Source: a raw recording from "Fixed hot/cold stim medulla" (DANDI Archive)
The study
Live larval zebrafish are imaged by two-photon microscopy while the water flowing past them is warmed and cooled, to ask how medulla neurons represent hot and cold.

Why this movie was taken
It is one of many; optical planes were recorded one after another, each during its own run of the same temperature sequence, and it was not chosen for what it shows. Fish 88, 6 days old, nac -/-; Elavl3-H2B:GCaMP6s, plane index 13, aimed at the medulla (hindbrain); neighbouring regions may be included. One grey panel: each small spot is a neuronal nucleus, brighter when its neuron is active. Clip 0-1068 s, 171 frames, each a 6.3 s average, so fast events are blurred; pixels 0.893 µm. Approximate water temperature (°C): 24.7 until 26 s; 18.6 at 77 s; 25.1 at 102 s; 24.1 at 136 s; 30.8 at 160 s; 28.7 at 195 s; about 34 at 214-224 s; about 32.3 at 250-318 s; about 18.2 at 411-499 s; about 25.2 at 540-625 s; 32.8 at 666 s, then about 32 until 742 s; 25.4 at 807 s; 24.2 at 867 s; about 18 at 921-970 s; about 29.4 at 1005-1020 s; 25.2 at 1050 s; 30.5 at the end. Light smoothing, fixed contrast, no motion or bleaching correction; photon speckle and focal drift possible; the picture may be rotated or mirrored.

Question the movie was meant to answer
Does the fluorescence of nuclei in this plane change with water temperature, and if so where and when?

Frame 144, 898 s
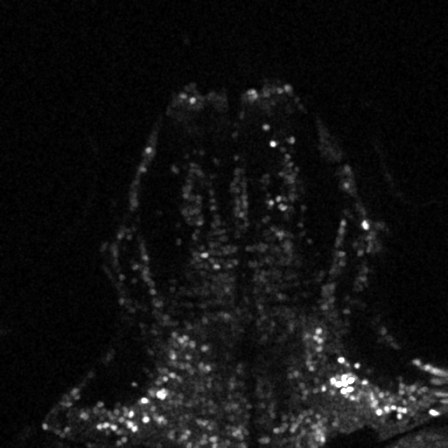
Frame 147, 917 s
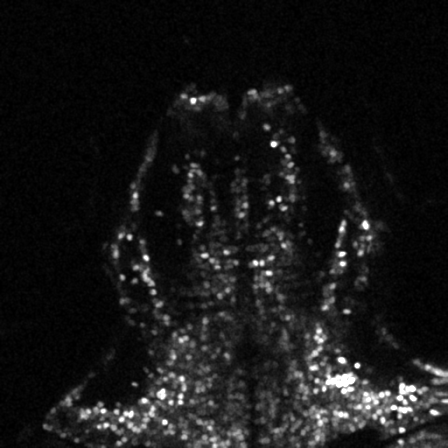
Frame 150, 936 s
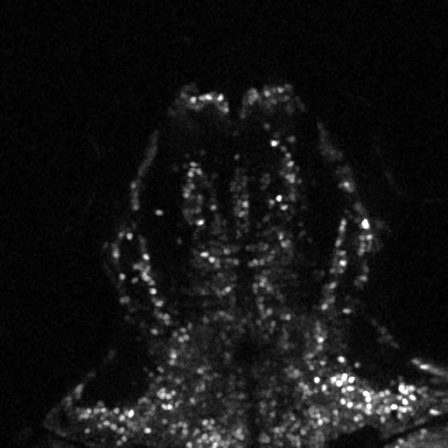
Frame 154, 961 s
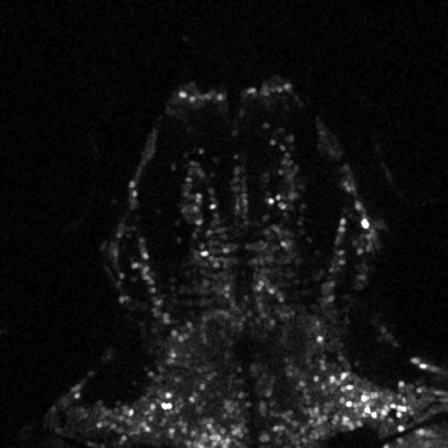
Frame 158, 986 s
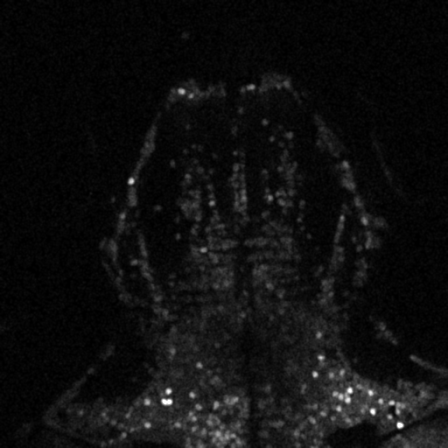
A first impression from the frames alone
A single column neuron appears to hold its calcium through the 25 °C pause and both long cold holds while its neighbours adapt. Seen in frames: this nucleus is bright at 792 and 823 s. At 854 s, when the compact group has faded, it still stands out alone. It is still bright at 961-974 s, after most of its column has gone quiet, and it is faint by 986 s and not distinct at 1005 s. A nucleus in the same place also outlasts its neighbours at 446-490 s. It is faint at 101 s, at roughly similar depth and similar water temperature to 854 s. Inference: this may be a tonic cold cell, or one that remembers recent cooling. The summary says all cold responses adapt, and this cell may be an exception. Nuclear GCaMP clears in seconds (established), so clearance alone is unlikely to bridge the pause.

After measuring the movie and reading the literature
A hindbrain cell signals "cooler than recently"
One nucleus in one baby zebrafish's hindbrain lit up in all three periods when the water was cooler than it had recently been and then faded slowly over minutes while its close neighbours went quiet, but most other nuclei that seemed to behave alike did not pass a check for shifting focus.

First, what came out against a wider claim. Nuclei resembling this one seemed to form a small class: 25 in four planes of the same fish met a three-part criterion. When I compared each at matched focal depth, 5 of 20 testable nuclei passed, this one included, and 15 failed. Two other fish gave 0 of 602 and 1 of 439, not above chance. I therefore claim one cell, in one recording.

That cell is real. It keeps its place to within a fraction of a pixel through the 25 C pause and the end of the final cold hold, while column neighbours 8-9 pixels away sit at 4-8% of their maximum. It retains 59% of its maximum through the pause and 73% and 88% of peak late in the two holds, the 95th to 98th percentile of cold cells in the plane. It responded in all three cooling bouts.

Six-second averaging cannot stretch a response over minutes, but it hides fast firing. Uncorrected focal drift, locked to temperature, is the serious threat. For this nucleus two depth-matched tests answer it: about 25 C after hot gives 386-489, about 25 C after cold gives 50-105; a second pass gives rewarming 0.22 and hot 0.17 of the pause signal. At 565-625 s the tissue is off focus, so that stretch says nothing. At crowded cold peaks neighbours merge with it.

It is not simply a tonic thermometer. A static threshold explains about 65% of the variance; the shortfall below a running average of the last 100-150 s explains 87-88%. It declines within the pause and both holds. Against this, the first bout lacks the expected difference between cooling and warming at 20.5-22.5 C, perhaps because it began from 24.7 C rather than 32 C, and faster adaptation plus some absolute-cold drive fits slightly better (up to 90%, more parameters). A partial tonic component is thus not excluded, and the fits are not cross-validated.

Nor is it clearly an exception. About three quarters of well-fitted cold cells in fish 88 planes and fish 92 prefer time constants of 80 s or more, though those traces are not depth-matched; this cell differs chiefly in its low threshold. The mechanism is untested.

The record states no result and no source paper was found (searches ending at). The nearest paper opened, on fly cold sensors, shows phasic-tonic cold coding on shorter time scales. What remains new is a single slow, low-threshold hindbrain cell: a new case of a known kind. Z-tracked imaging, longer holds and more fish would decide whether it has company.

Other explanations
1. Mixed phasic-tonic cell (faster adaptation plus an absolute-cold term): about 15%. For: R2 0.85-0.90, slightly better. Against: extra parameters; the pure slow form does nearly as well. Needs longer holds; cannot be run here.
2. Pure tonic (absolute cold) cell: about 5%. For: active in all cold holds; the first bout shows no hysteresis in the expected direction at 20.5-22.5 C. Against: hysteresis at about 25 C and 22 C in later bouts at matched depth, static R2 0.64-0.66, decline in holds.
3. Focal drift bringing a steadily bright nucleus into plane: about 5%. For: the plane moves with temperature, onset at 773-786 s coincides with a shift, and drift explains or cannot be separated from most look-alikes. Against, for this nucleus: two depth-matched tests, rewarming/pause 0.22 and hot/pause 0.17.
4. Different nuclei at the spot: about 2% for pause and late holds (centroid SD <=0.34 px); not excluded at crowded peaks.
5. Slow calcium clearance: under 1%. 465 to 27 in about 19 s at 980-999 s (focus also shifts there), and renewed rise with cooling.
6. Behavioural or arousal state, or a memory circuit: 2-3% as sole cause; swimming is not available.

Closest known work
Nearest opened: PMC9358291, Drosophila larval CIII cold sensors. Same: phasic response to cooling, tonic component, suppression on warming, cell-to-cell spread in activation temperature, a minority without an initial peak. Differs: primary sensory neurons, noxious cold, 50-60 s windows, model inactivation of about 3-20 s. Left as new: one vertebrate hindbrain nucleus with adaptation of about 100 s and activity at neutral 24-25 C.
PMC12151342 (opened): larval zebrafish thermal behaviour, Elavl3-H2B:GCaMP6s stock. Passages found describe no slow cold neurons in the medulla.
PMC13171105 (opened): mouse cold-selective lamina I projection neurons. Same: central cold cells. Passages read do not address minute-scale adaptation of them.
PMC10624821 (abstract in search only): fly second-order thermosensory neurons with transient ON responses; fast, not specific to cooling.
PMC4558426 (search only): two ant cold neurons coding different thermal parameters.
PMC5985529 (tried, not in the collection); recalled zebrafish heat-circuit work was therefore not tested.

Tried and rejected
Population claim: depth control run on every selected nucleus. In fish 88, 5 of 20 testable pass, 15 fail, 5 untestable. The test is harsh for some, since only 2-6 rewarming frames match and these may fall early in rewarming; it still removes the support for a class.
Reverse test (brighter in the 25 C hold after cold than in the pause): as many or more nuclei than the forward test in fish 88 (22 v 13, 58 v 13, 34 v 24, 21 v 19), also 12 v 7 in fish 92, 0 v 64 in fish 95; pause-only counts are not evidence.
Circular-shift nulls (means 0.2-0.5 in fish 88, maxima 2-3) do not reproduce stimulus-locked drift.
Full-frame registration replaced by local. Planes 12 and 11 at the same site: nearest peaks 3-4 px away with different traces, not the same cell. 565-625 s discarded as off focus. Fish 95 has few well-fitted cold cells (25).
Not run: cross-validated model fits, varied hold length, z-tracked imaging.

